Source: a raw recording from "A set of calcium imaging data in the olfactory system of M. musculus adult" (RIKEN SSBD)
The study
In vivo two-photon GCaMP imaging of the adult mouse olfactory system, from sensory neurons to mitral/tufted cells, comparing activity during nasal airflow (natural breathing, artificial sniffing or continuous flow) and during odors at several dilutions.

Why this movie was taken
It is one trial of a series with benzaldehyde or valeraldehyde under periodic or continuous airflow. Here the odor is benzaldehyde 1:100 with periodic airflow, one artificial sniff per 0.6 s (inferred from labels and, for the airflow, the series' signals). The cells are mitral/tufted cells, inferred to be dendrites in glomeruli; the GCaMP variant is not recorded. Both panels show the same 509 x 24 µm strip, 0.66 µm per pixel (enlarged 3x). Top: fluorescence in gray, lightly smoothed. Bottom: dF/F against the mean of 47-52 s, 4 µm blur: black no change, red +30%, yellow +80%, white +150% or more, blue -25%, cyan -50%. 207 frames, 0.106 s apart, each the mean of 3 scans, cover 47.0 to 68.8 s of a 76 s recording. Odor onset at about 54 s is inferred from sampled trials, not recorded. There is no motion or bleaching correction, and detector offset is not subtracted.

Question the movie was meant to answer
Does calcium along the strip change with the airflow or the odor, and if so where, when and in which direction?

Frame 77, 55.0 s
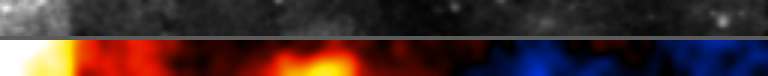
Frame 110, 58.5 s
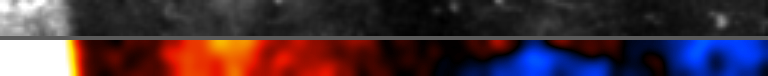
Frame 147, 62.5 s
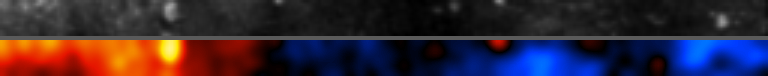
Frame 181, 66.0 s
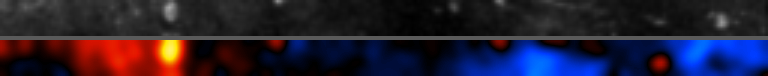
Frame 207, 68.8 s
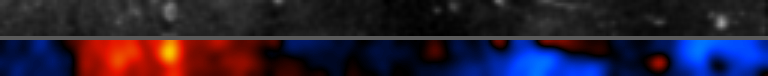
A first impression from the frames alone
After the odor ends, airflow pulses drive border tufts harder than the odor did, and far harder than before it. Seen: border tufts cycled by only about 5% before odor and peaked at 50-85% during it. They paused at 60.4-60.9 s, then returned to about 110% per sniff, fading to about 40% by 68.8 s. The post-odor response is thus many times the original airflow response and exceeds the last odor peaks. The notes report that the benzaldehyde trial with continuous airflow and the valeraldehyde trials lack it. Inference: pulses may carry residual benzaldehyde at a dilution that drives this glomerulus better than 1:100, where inhibition, antagonism or adaptation may limit it. The tufts may instead be released from odor-driven inhibition, or receptor neurons may stay sensitized to airflow. The slow fade fits washout but does not exclude the others.

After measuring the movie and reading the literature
Sniffs after benzaldehyde drive one glomerulus harder
In one recording, after a six-second benzaldehyde stimulus ended, each artificial sniff still excited one spot in a mouse's olfactory bulb, at first about twice as strongly as the last sniffs of the odor itself, perhaps because leftover, weaker odor was still being drawn in, which was not tested.

What is missing comes first. There is one sniffed-benzaldehyde trial, no odor sensor, no lower dilution and no receptor-axon imaging of this strip. The cause is untested.

What is seen is clear. Glomerulus B, beside the brightest benzaldehyde-driven glomerulus A, barely follows clean sniffs before odor (peak dF/F 0.05). It answers the first odor sniff at 0.85, sinks to about 0.50, and after odor climbs to 1.09 before fading to 0.37. Post-odor sniffs exceed every pre-odor cycle in 12 of 12 windows, the late-odor peak in 10 of 12, but the first odor sniff in only 6 of 12; the whole-cycle mean is hardly above that of the first two odor cycles (0.53 vs 0.49). The effect survives a sampling-independent fit and appears in the grey data. Drift is below half a pixel.

Two points temper it. The short silence at odor end also occurs in both valeraldehyde periodic trials, so it is probably a skipped or re-timed sniff. And B reaches about 1.1 with every benzaldehyde pulse under continuous airflow, so the unusual phase may be its depressed response during sniffed benzaldehyde.

Valeraldehyde drove B harder, yet later sniffs raised it in 0 of 12 windows in each of two trials. Strong activity alone therefore does not sensitise B.

Leftover benzaldehyde is my favoured cause (about 65%): A (7 of 12) and C (12 of 12) also stay above pre-odor and fade, and E and F remain suppressed. Against it, D, also benzaldehyde-driven, is silent in 0 of 12 windows raised; the continuous trial shows no residual signal; and lasting suppression can outlive odor there too. Circuit rebound is the main rival (about 20%): D shows a small rebound after being suppressed by valeraldehyde, in 12 and 11 of 12 windows. Why B is limited during odor is not shown; C alone cannot be responsible, since C grows equally in the continuous trial while B holds.

The nearest known result is PMC6597857, where small post-odor inhalation transients were ascribed to incomplete clearance. Rise-then-fall concentration responses are in PMC11908152 and lasting OFF responses in PMC13066794. What is left is one glomerulus in which post-odor sniffs beat late-odor sniffs. The likely source paper could not be read.

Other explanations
- Release from odor-driven inhibition or another circuit OFF response, without residual odor (about 20%). For: B was progressively reduced during odor; this preparation shows OFF-type rebound, since D is suppressed during valeraldehyde (-0.07) and then exceeds every pre-odor cycle in 12 and 11 of 12 windows in the two trials, and E's cycles overshoot (up to 0.43 against a pre-odor 95th percentile of 0.30). Against: those rebounds are small (D mean 0.03-0.04); B was never below baseline during odor; A and C persist without having been reduced.
- Airflow sensitisation of receptor neurons or tufted cells (about 8%). For: B follows clean sniffs slightly before odor. Against: valeraldehyde drove B harder and left 0 of 12 windows raised in 2 of 2 trials. A benzaldehyde-specific form is not excluded.
- Valeraldehyde or other contamination (about 4%). For: the profile over x 75-400 correlates about equally with valeraldehyde (0.90) and continuous benzaldehyde (0.92). Against: C's post-odor size and the lasting E suppression.
- Recording or rendering artefact (about 2%): drift at most 0.4 movie pixel, no repeated frames, <0.1% saturated grey pixels, same result in grey units. Axial shift cannot be measured.
- Remainder: unknown, including an olfactometer valve that leaked in this trial.

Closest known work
Nearest: PMC6597857 (opened at passages): artificial inhalation with GCaMP imaging of mouse mitral/tufted cells; small transients right after odor are attributed to incomplete clearance from in front of or inside the nose. Same: post-odor, inhalation-linked responses and the cause favoured here. Left as new: in one glomerulus the post-odor sniffs exceed late-odor sniffs (10 of 12).

PMC11908152 (opened at passages): in mitral/tufted glomeruli, benzaldehyde among the odors, nearly half rise then fall with concentration, explained by intra- and interglomerular inhibition. Same: a lower dose can drive a glomerulus more. Differs: separate steady concentrations, awake mice.

PMC13066794 (opened at passages): mouse mitral/tufted glomerular OFF responses, anticorrelated with ON, long lasting, attributed to release from inhibition, odor timing checked by photoionization. Same: seconds of post-odor activity, including rebound excitation. Differs: here the glomerulus is also ON-responsive and sniff-locked.

PMC6397952 (opened at passages): some mitral/tufted cells respond to concentration decrements across sniffs. Differs: single cells, concentration steps.

Abstract only: PMC5719977, mitral cells adapt to background odor; PMC7335155, antagonism in mouse receptor neurons.

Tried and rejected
- Could processing produce it? Frames average 3 scans (0.106 s, about 5.6 per sniff), so single peaks are slightly blurred and undersampled; a harmonic fit and whole-cycle means give the same late-odor to post-odor ratio. Colour clipping at 1.5 affects A during odor and, slightly, the soma's brightest pixels, but not B's mean of about 1.1; unclipped grey gives B 38.8 then 57.9 units against a pre-odor 20.4. Both panels share one scan, so this is not independent. The unsubtracted offset lowers all dF/F values and makes comparisons between trials approximate. The excerpt ends at 68.8 of 76 s, so the end of the response is not seen.
- Spill from A: A falls while B rises, and B's edges are sharp.
- Sniff phase cannot separate odor-driven from airflow-driven responses: the clock shifts at odor end by 0.67 cycle here and about 0.07 in the valeraldehyde trials.
- C as sole source of inhibition on B: rejected by the continuous trial.
- My earlier statement that sniffs after valeraldehyde evoke nothing extra was too strong: it holds for B, but C is slightly raised in 8 and 9 of 12 windows and D in 12 and 11 of 12.

